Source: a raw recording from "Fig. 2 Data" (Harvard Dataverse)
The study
The authors measure how long fluorescent proteins take to mature in living cells. This deposit is one time-lapse experiment with three strains on one agarose microfluidic chip: mut1 and mut2 (inferred GFPmut1 and GFPmut2) and MG (inferred non-fluorescent parent, an autofluorescence control).

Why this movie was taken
It is one of 20 tracks cropped by the authors from five fields; this is track 2 in field 3, strain mut1. Live bacteria (inferred E. coli; promoter not recorded) lie in a track 100 µm long and 1.2 µm deep, with flow gutters at the ends (layout inferred), in M9-based medium, logged temperature 34.5 (°C inferred), 40x objective. Top panel: phase contrast, cells dark. Bottom: the same place in the GFP channel, brighter meaning more signal, including autofluorescence. 138 frames, one every 3 min (minutes inferred), 0 to 411 min; 0.099 µm per pixel (inferred). No stimulus or medium switch is recorded. Fluorescence is lightly smoothed and background-subtracted, at fixed contrast, without bleaching correction. Loose cells outside the track may be another strain.

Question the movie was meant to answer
How do the cells in the track grow and divide, if at all, and how does their GFP-channel signal vary between cells and over time? (Inferred; the record does not state the movie's exact purpose.)

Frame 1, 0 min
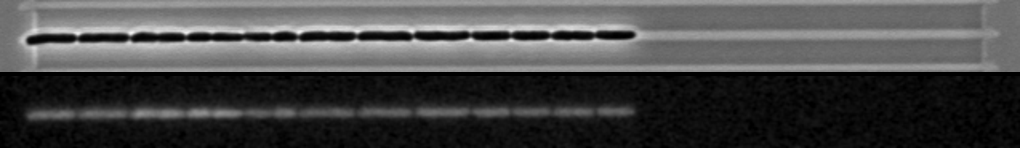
The system is a single-file lineage of rod-shaped bacteria, probably E. coli, confined in a narrow agarose track. Each rod normally elongates by inserting new wall along its sides, then builds a septum at midcell and splits in two. In a track this narrow, growth can only push neighbours along the line, eventually out into the flow gutters at the ends, while nutrients and oxygen can reach cells through the agarose and medium. The cells presumably make GFPmut1, which must fold and then oxidise its own chromophore before it shines. Signal per cell volume therefore reflects synthesis and maturation set against dilution by growth, plus autofluorescence and any bleaching. The movie will test whether these cells grow and divide, and how steady their signal is.

At the start, about a dozen rods, most 4 to 6 µm long, fill roughly 60 µm from one end of the track, leaving the rest empty for expansion. Several rods narrow near their middles, suggesting septation in progress, so the cells are probably at different cell-cycle stages. All of them give a modest signal above the empty track, and two neighbouring rods near the occupied end are brighter, possibly sisters sharing inherited protein. One frame cannot show whether they are growing.

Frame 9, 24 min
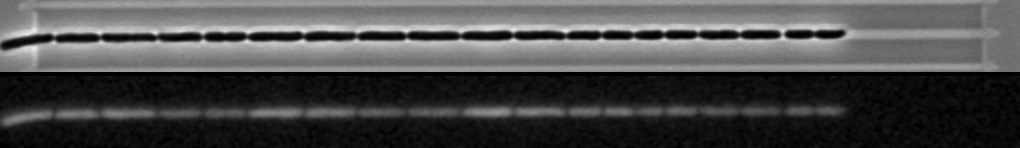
The bacteria are in active exponential growth, adding wall along their length and dividing throughout the line. Around 12 rods have become 19, and the line has stretched from about 60 to 83 µm, despite losing roughly four cells into the gutter at the occupied end. Before that loss, and in cells I can follow, length rises by about 7% per 3 min, a doubling time near half an hour. Each rod pushes on its neighbours, driving one end into empty track while the cell at the other end swings sideways as it leaves confinement. Divisions are not aligned: the shortest, newest rods sit toward the advancing end.

Per-cell signal across the line stays roughly level during this dilution, so the cells are probably making and maturing new GFP about as fast as growth dilutes it. The two brighter rods near the gutter each divided into similarly bright daughters, three of which remain, which supports inheritance of protein or expression level. Two mid-line rods behaved differently: each was only average or slightly dim at first, yet its descendants became bright pairs, gaining about 35 to 50% while nearly doubling in length. Their net synthesis and maturation must have outpaced dilution, so expression can also rise within a single generation.

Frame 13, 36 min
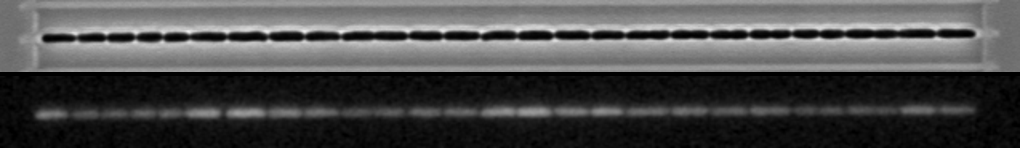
The bacteria are still growing at full speed and have almost used up the empty track, so further growth must become loss into the gutters. The stretch from the mid-line bright lineage nearest the occupied gutter to the advancing tip lengthened by about 32% in 12 min, close to 7% in every 3 min, confirming a doubling time near 30 min with no visible crowding penalty.

The direction of movement changed, however. The tip advanced about 4 µm per frame until 33 min, then under 1 µm as it came up to the far mouth of the track, where it stopped short of the gutter. Over the same 3 min about three rods were expelled at the occupied end and the mid-line cells slid several micrometres that way. The far mouth probably resists a leading rod more than the open exit does, so the line took the easier way out.

About 25 cells remain. Of the bright lineage beside the occupied gutter, only one descendant is left. In cells that stayed, daughters resemble their mothers in signal and bright and dim families persist, so expression differences outlast a division despite dilution.

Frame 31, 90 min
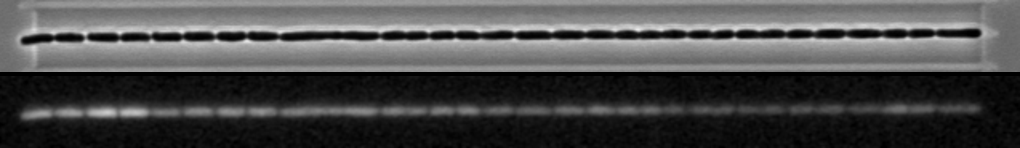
The bacteria have turned the track into a flow-through culture: each cell keeps doubling, but growth now replaces cells lost to the gutters. The line stays about 91 to 95 µm long and holds about 30 rods, while the bright mid-line pair from 36 min has become eight descendants lying against the originally occupied gutter. Every cell that stood between that pair and the gutter is gone. The family's length rose about 3.5-fold from 36 to 90 min, so it still doubles in about 30 min; the line as a whole takes slightly longer, about 33 min. The far end's stall was temporary: after 48 min cells left there too, so the line now spreads both ways from an interior zone, whose lineages persist longest.

One rod next to this family has reached about 10 µm with only shallow notches, yet it kept pace in length with its divided neighbours, so separation is probably delayed rather than growth.

GFP signal remains broadly steady across the line, but the bright pair's two branches have parted. One branch's four descendants now outshine their founder, having brightened while growing more than threefold, and the other branch's four have slipped part-way toward the average. Expression memory therefore fades over a few generations, by drift upward as well as downward.

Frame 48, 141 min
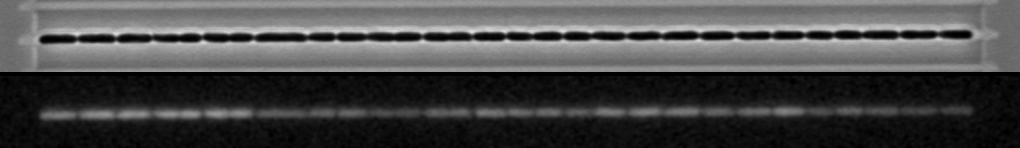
The bacteria remain in exponential growth, and expulsion at the gutters balances it. The line holds about 90 µm and nearly 30 rods. One rod that was about 3 µm long and 40 µm from the originally occupied gutter at 90 min has become a family roughly 9.7 µm long, a doubling time just over 30 min. The line as a whole is now slightly slower, near 35 min, so lineages differ.

Growth behind them pushed out the brightest of the earlier descendants by 99 min and the rest of the cells nearer this gutter by 141 min. Rods swung out at the far end too, at 99 min. The unusually long rod did begin to separate: by about 102 min it had cut off a daughter near 3 µm long at its gutter-side end. The remaining stretch grew to nearly 10 µm with only shallow notches at 114 min before being expelled, so division in this lineage was late and off-centre rather than absent.

The bright block now at this gutter mixes a bright mid-line pair's descendants with the family above, whose founder was only average and whose signal rose by about 60% from 90 min as it grew threefold. Neighbouring lineages stay dim. Expression therefore drifts up as well as down over one to two generations, while overall signal keeps pace with dilution.

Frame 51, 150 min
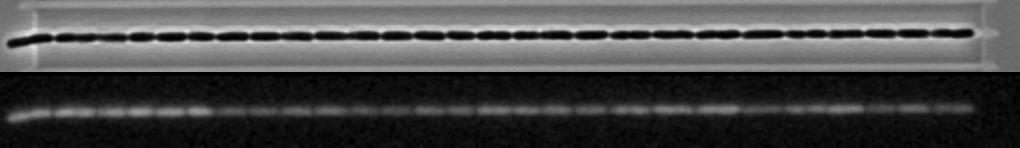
The bacteria are still turning growth into outflow from both ends, with new material spreading from the middle of the track. At the gutter beside the bright block, its leading rod swung sideways at 144 min and was gone by 147; the next rod has now taken its place, tilting out of confinement with a dip in GFP signal near its middle, so it is probably septating as it leaves. Two rods also disappeared from the far end by 150 min. Cells near the track's centre barely moved, so lineages there should persist longest.

The stretch between the bright block and the bright rod near the far gutter lengthened by about 18% in 9 min. That implies a doubling time of 35 to 40 min, slightly slower than before, though the interval is short and boundaries are uncertain.

The roughly 5 µm dim rod bordering the bright block split by 144 min into two equally dim daughters. Bright and dim families keep their levels, consistent with synthesis and maturation matching dilution.

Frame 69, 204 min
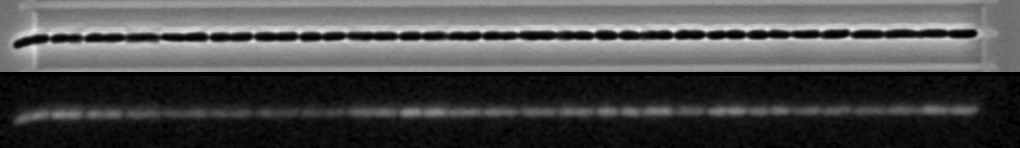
The bacteria keep growing and spilling from both gutters, but somewhat more slowly than early on. Four neighbouring rods, a middling pair beside a dim pair, lengthened together about 2.5-fold in 54 min. That implies a doubling time near 40 min and supports the slowdown suspected at 150 min. Imaging light or altered supply could contribute, but the movie cannot distinguish these.

The bright block was expelled by about 186 min, then its dim neighbours followed, one swinging sharply into the gutter at 195 min. The middling pair, now four rods, leads the line. A dim rod at the far end grew from about 4 to nearly 7 µm before leaving around 177 min. The interior shifted first toward the far end, then back, so the zone of least movement wanders as exits ease on either side.

The dim pair's descendants stay dim through at least one division. Most of the change along the track therefore reflects lineage replacement, while synthesis and maturation still roughly offset dilution.

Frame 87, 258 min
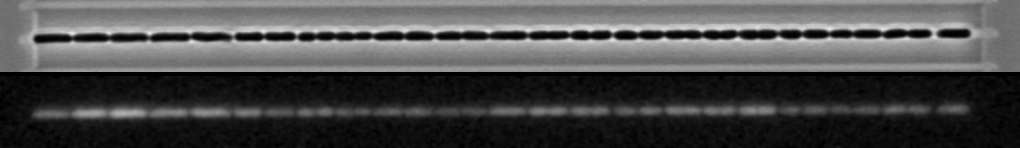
The bacteria are still replacing everything lost at the gutters, with clear differences in pace between lineages. The brightest interior pair, about 4.4 µm in combined length at 204 min, has become a family of four spanning roughly 15.5 µm. That is a doubling time near 30 min, and the neighbouring pair also grew about 2.2-fold in 36 min. The line as a whole, however, still doubles only about every 40 min, much as at 204 min, and the cells around the still zone took close to 50. The bright family is therefore a fast lineage, not a sign that early growth has returned.

Growth carried this family about 30 µm toward the originally occupied gutter, pushing out the middling rods and then the whole dim block by 249 min. Brightening near that gutter is thus mostly lineage replacement, not induction. At the far end a rod swung out at 240 min.

The pair began nearly equal, but one branch brightened by about 30% while growing threefold, and the other merely held its level, still above average. In the brighter branch net synthesis and maturation outpaced dilution, so sister lineages parted within one or two generations, probably through fluctuating synthesis.

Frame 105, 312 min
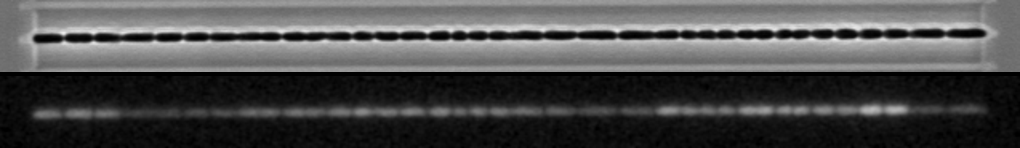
The bacteria keep growing and spilling from both gutters, but more slowly than early on. The stretch from a dim interior pair to the bright rod nearest the far gutter expanded from about 33 to 76 µm, a 2.3-fold gain in 54 min and a doubling time near 44 min, the slowest sustained pace so far. Individual lineages still vary. Its cause remains open.

The bright family at the originally occupied gutter was expelled by 291 min, its last rod swinging sharply sideways at 288. The still zone now lies nearer the far end, so most growth exits the other way.

That bright rod near the far gutter gave two similar daughters by 276 min. Both divided, but the outer branch then brightened clearly above the inner one by 303 min, ending about 50% brighter than it began while the inner branch stayed level. Because the outer branch grew about 2.5-fold while brightening, net synthesis and maturation must have outpaced dilution there, probably a fluctuation in expression. A dim rod nearer the far exit did the same between 258 and 282 min, rising from below average to clearly above it, before its descendants were expelled.

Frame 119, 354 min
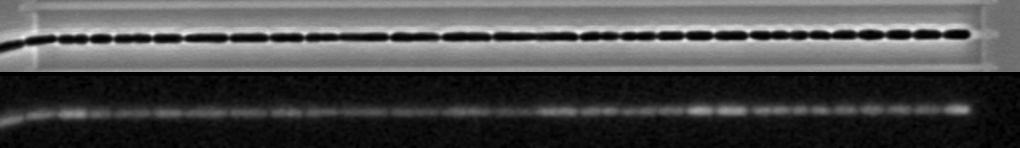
The bacteria are still growing at the slower pace: the stretch between the inner bright block and the bright pair near the far gutter expanded from about 20 to 39 µm, a doubling time near 42 min that agrees with 312 min. The line stays full because excess cells leave at both ends. Cells about two-thirds along the track stayed put until 327 min, then slid 12 µm toward the originally occupied gutter, where a rod now bends out, so the still zone has moved closer to the far gutter.

Two dim rods left the far end by 327 min, putting the bright pair at the exit; the end brightened by replacement, not induction. This pair lengthened about 1.5-fold, to roughly 7 µm, in 21 min and gave four similarly bright daughters by 333 min, of which only one remains. These cells grew at least as fast as their neighbours, so extra GFP synthesis probably explains their brightness better than weaker dilution.

Elsewhere the line has dimmed: its median signal fell by nearly a fifth from 312 min. The retained lineages fell by about as much themselves, so this is not only replacement; for now dilution outruns net synthesis and maturation in most families.

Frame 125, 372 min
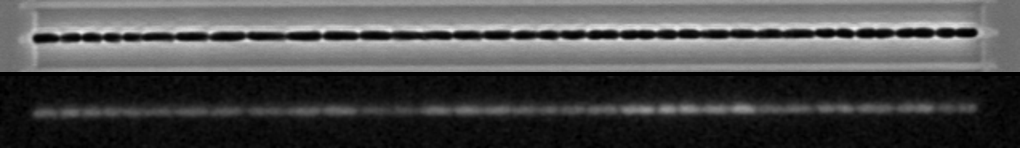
The bacteria are still growing at the slower late pace and losing the surplus from both ends. The stretch from the inner bright block to the bright pair about two-thirds along lengthened steadily by about 1.3-fold in 18 min, a doubling time of 40 to 45 min, close to the previous two estimates.

The last bright rod sat at the far exit until 363 min and was gone by 366, so that end dimmed by replacement. While it stayed there, growth drove the interior toward the originally occupied gutter; afterward, rods near the far exit moved outward. At 366 min a small gap briefly opened some 16 µm inside the other exit, within a column that had slid 4 to 5 µm outward in 3 min. A line driven only by growth from behind should stay closed, so flow perhaps also pulls on the rods at the exit.

The bright pair has split into probably four daughters, slightly dimmer than their mothers. Its two neighbours toward the far gutter have gained signal while lengthening, the outer one by about a third. Their synthesis and maturation outpaced dilution, another sign of drifting expression.

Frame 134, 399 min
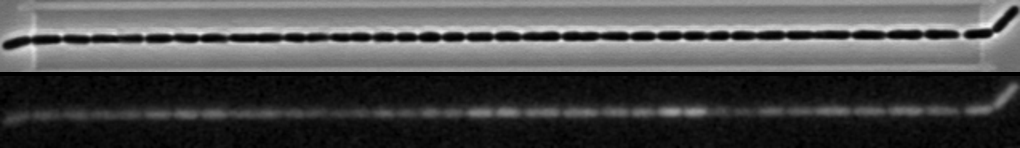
The bacteria are still doubling and discarding the surplus, now somewhat faster. The stretch from the inner bright block to the brightest rods lengthened about 1.7-fold in 27 min, a doubling time near 35 min. The cells between the two exits as a whole kept the same pace, so the late slowdown has eased across the line.

Until 396 min most of this growth pushed the interior toward the originally occupied gutter, expelling several rods there, while the far exit lost its dim rods by 390 min. That end then brightened by replacement. By 399 min its leading rod has swung sharply sideways, and the brightest rods have slid back outward. A gap behind the departing cells again suggests that flow pulls on them.

Of the two neighbours I thought had gained signal at 372 min, only the outer one clearly stayed bright. It split by 390 min into two similarly bright daughters, still abutting dim cells, so GFP levels follow descent rather than position in the track.

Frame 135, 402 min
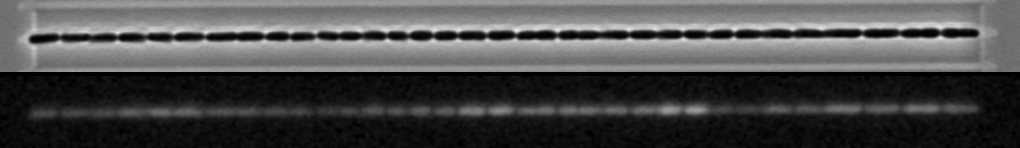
The bacteria are still growing at about the 399 min pace, and both ends have now shed their surplus at once. The rods retained between the exits lengthened together from roughly 89 to 94 µm in 3 min. That 5 to 6% gain implies a doubling time of 35 to 40 min, although one frame pair makes this a loose estimate.

Two rods left at each end. At the far exit, the sideways rod took with it the neighbour that had already separated from the line by a gap, which supports flow pulling on protruding cells. At the originally occupied exit, the tilted rod and the one behind it went, and the inner bright block slid almost 3 µm that way. The brightest rods, two-thirds along, barely moved, so growth spread outward on both sides of them.

The far end dimmed because brighter rods departed. Retained bright and dim families keep their GFP contrast, as expected if synthesis and maturation still roughly balance dilution.

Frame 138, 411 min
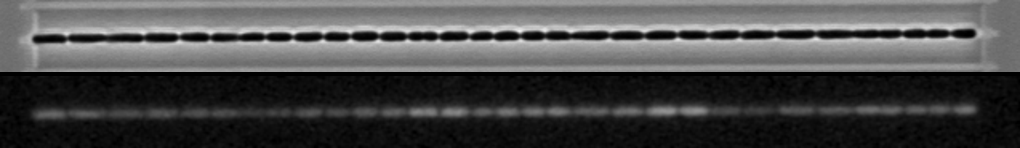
The bacteria finish the movie still growing exponentially and exporting the surplus at both ends. The brightest rods and the bright block about 20 µm inward of them, which descends from the bright pair of 354 min, mark a stretch that lengthened about 1.2-fold in 9 min (roughly 25 to 30 µm). This again gives a doubling time near 35 min, which supports the loose estimate at 402 min. The brightest rods remain near the still zone, while that block slid nearly 5 µm toward the originally occupied gutter.

That growth expelled about four rods there, bringing a somewhat brighter pair to the exit. At the far end, a rod with a partial midcell constriction protruded past the track mouth at 405 min and was gone by 408. The brighter rod behind it had split into two similar daughters, and the outer one left by 411 min.

The brightest rods lengthened with little dimming, and their neighbours toward the far gutter stayed dim. The line's median signal has been level since about 372 min, so synthesis and maturation again nearly balance dilution, but at about a quarter below the 312 min level and 15% below the start. Expression differences are still carried by lineage.

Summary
This single-file line of rod-shaped bacteria, probably E. coli, became a self-renewing culture: each cell elongated and divided, and once the track was full, growth pushed the surplus into the gutters. About 12 rods at 0 min became 19 by 24 min, doubling in length about every 30 min. The tip reached the far mouth by 36 min; cells also left that end after 48 min. From then on the line held about 90 µm and about 30 rods, its occupants continually replaced by descendants of cells in a wandering interior still zone. Doubling times lengthened gradually, from 30 min at first to about 35 at 90 to 141 min, about 40 at 150 to 258, and 45 at 258 to 312, then recovered to near 35 at the end, with differences between lineages throughout. GFP signal stayed within about 10% until 258 min, so synthesis and maturation nearly balanced dilution by growth. It rose slightly by 312 min, fell by about a quarter by 372 min, then levelled. Bright and dim families persisted for one or two generations, then drifted up or down.

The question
The movie answers the growth question clearly. The cells grow and divide throughout: 0 to 36 min shows the line filling the track, and 90 to 411 min shows continued division balanced by loss at both ends. The cause of the slowdown is not settled. A GFP-free parent track in another field slowed similarly, so GFP is not required for it, whereas a mut2 track in this same field stayed near 35 min, so the imaging light those two tracks share is unlikely to be the whole cause.

It answers the signal question well for differences between cells. Neighbouring families differ visibly at 0, 90, 258, 372 and 411 min, and daughters usually resemble mothers. Much local brightening or dimming is lineage replacement, but real changes within lineages also occur. The late fall is one of them: retained families dimmed themselves between 312 and 354 min, while the mut2 track in the same field did not dim, which argues against lamp or focus drift. Cells of the GFP-free parent read about a quarter of this track's signal, so most of it is GFP. Bleaching was not measured. The movie cannot give a maturation time, because synthesis is never visibly stopped.

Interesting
First, expression drifts upward as readily as it fades. The pair followed from 204 to 258 min began nearly equal, then one branch brightened by about 30% while the other held level; between 258 and 312 min another branch gained about 50% while growing 2.5-fold. Unequal partitioning at division cannot by itself sustain a rise through such growth, so fluctuating synthesis is the likelier cause. I am confident of the pattern, less of the cause. Sister-cell correlations, with a second-colour reporter from an identical promoter, would test it.

Second, one rod reached about 10 µm by 90 min with only shallow notches, yet lengthened like its divided neighbours. By about 102 min it had cut off a 3 µm daughter from one end, and the rest grew to nearly 10 µm again. Septation or separation was probably late and off-centre while elongation continued. Confidence is moderate, because phase contrast can miss a closed septum; membrane dye or labelled FtsZ would resolve it.

Third, the still zone wanders, and with it which lineages persist. Uneven exit resistance, with flow pulling on protruding rods, could steer it; gaps within the outward-sliding column at 366 min and behind departing cells at 399 min fit. The wandering is clear, the mechanism a guess. Varying gutter flow while tracking displacement would test it.

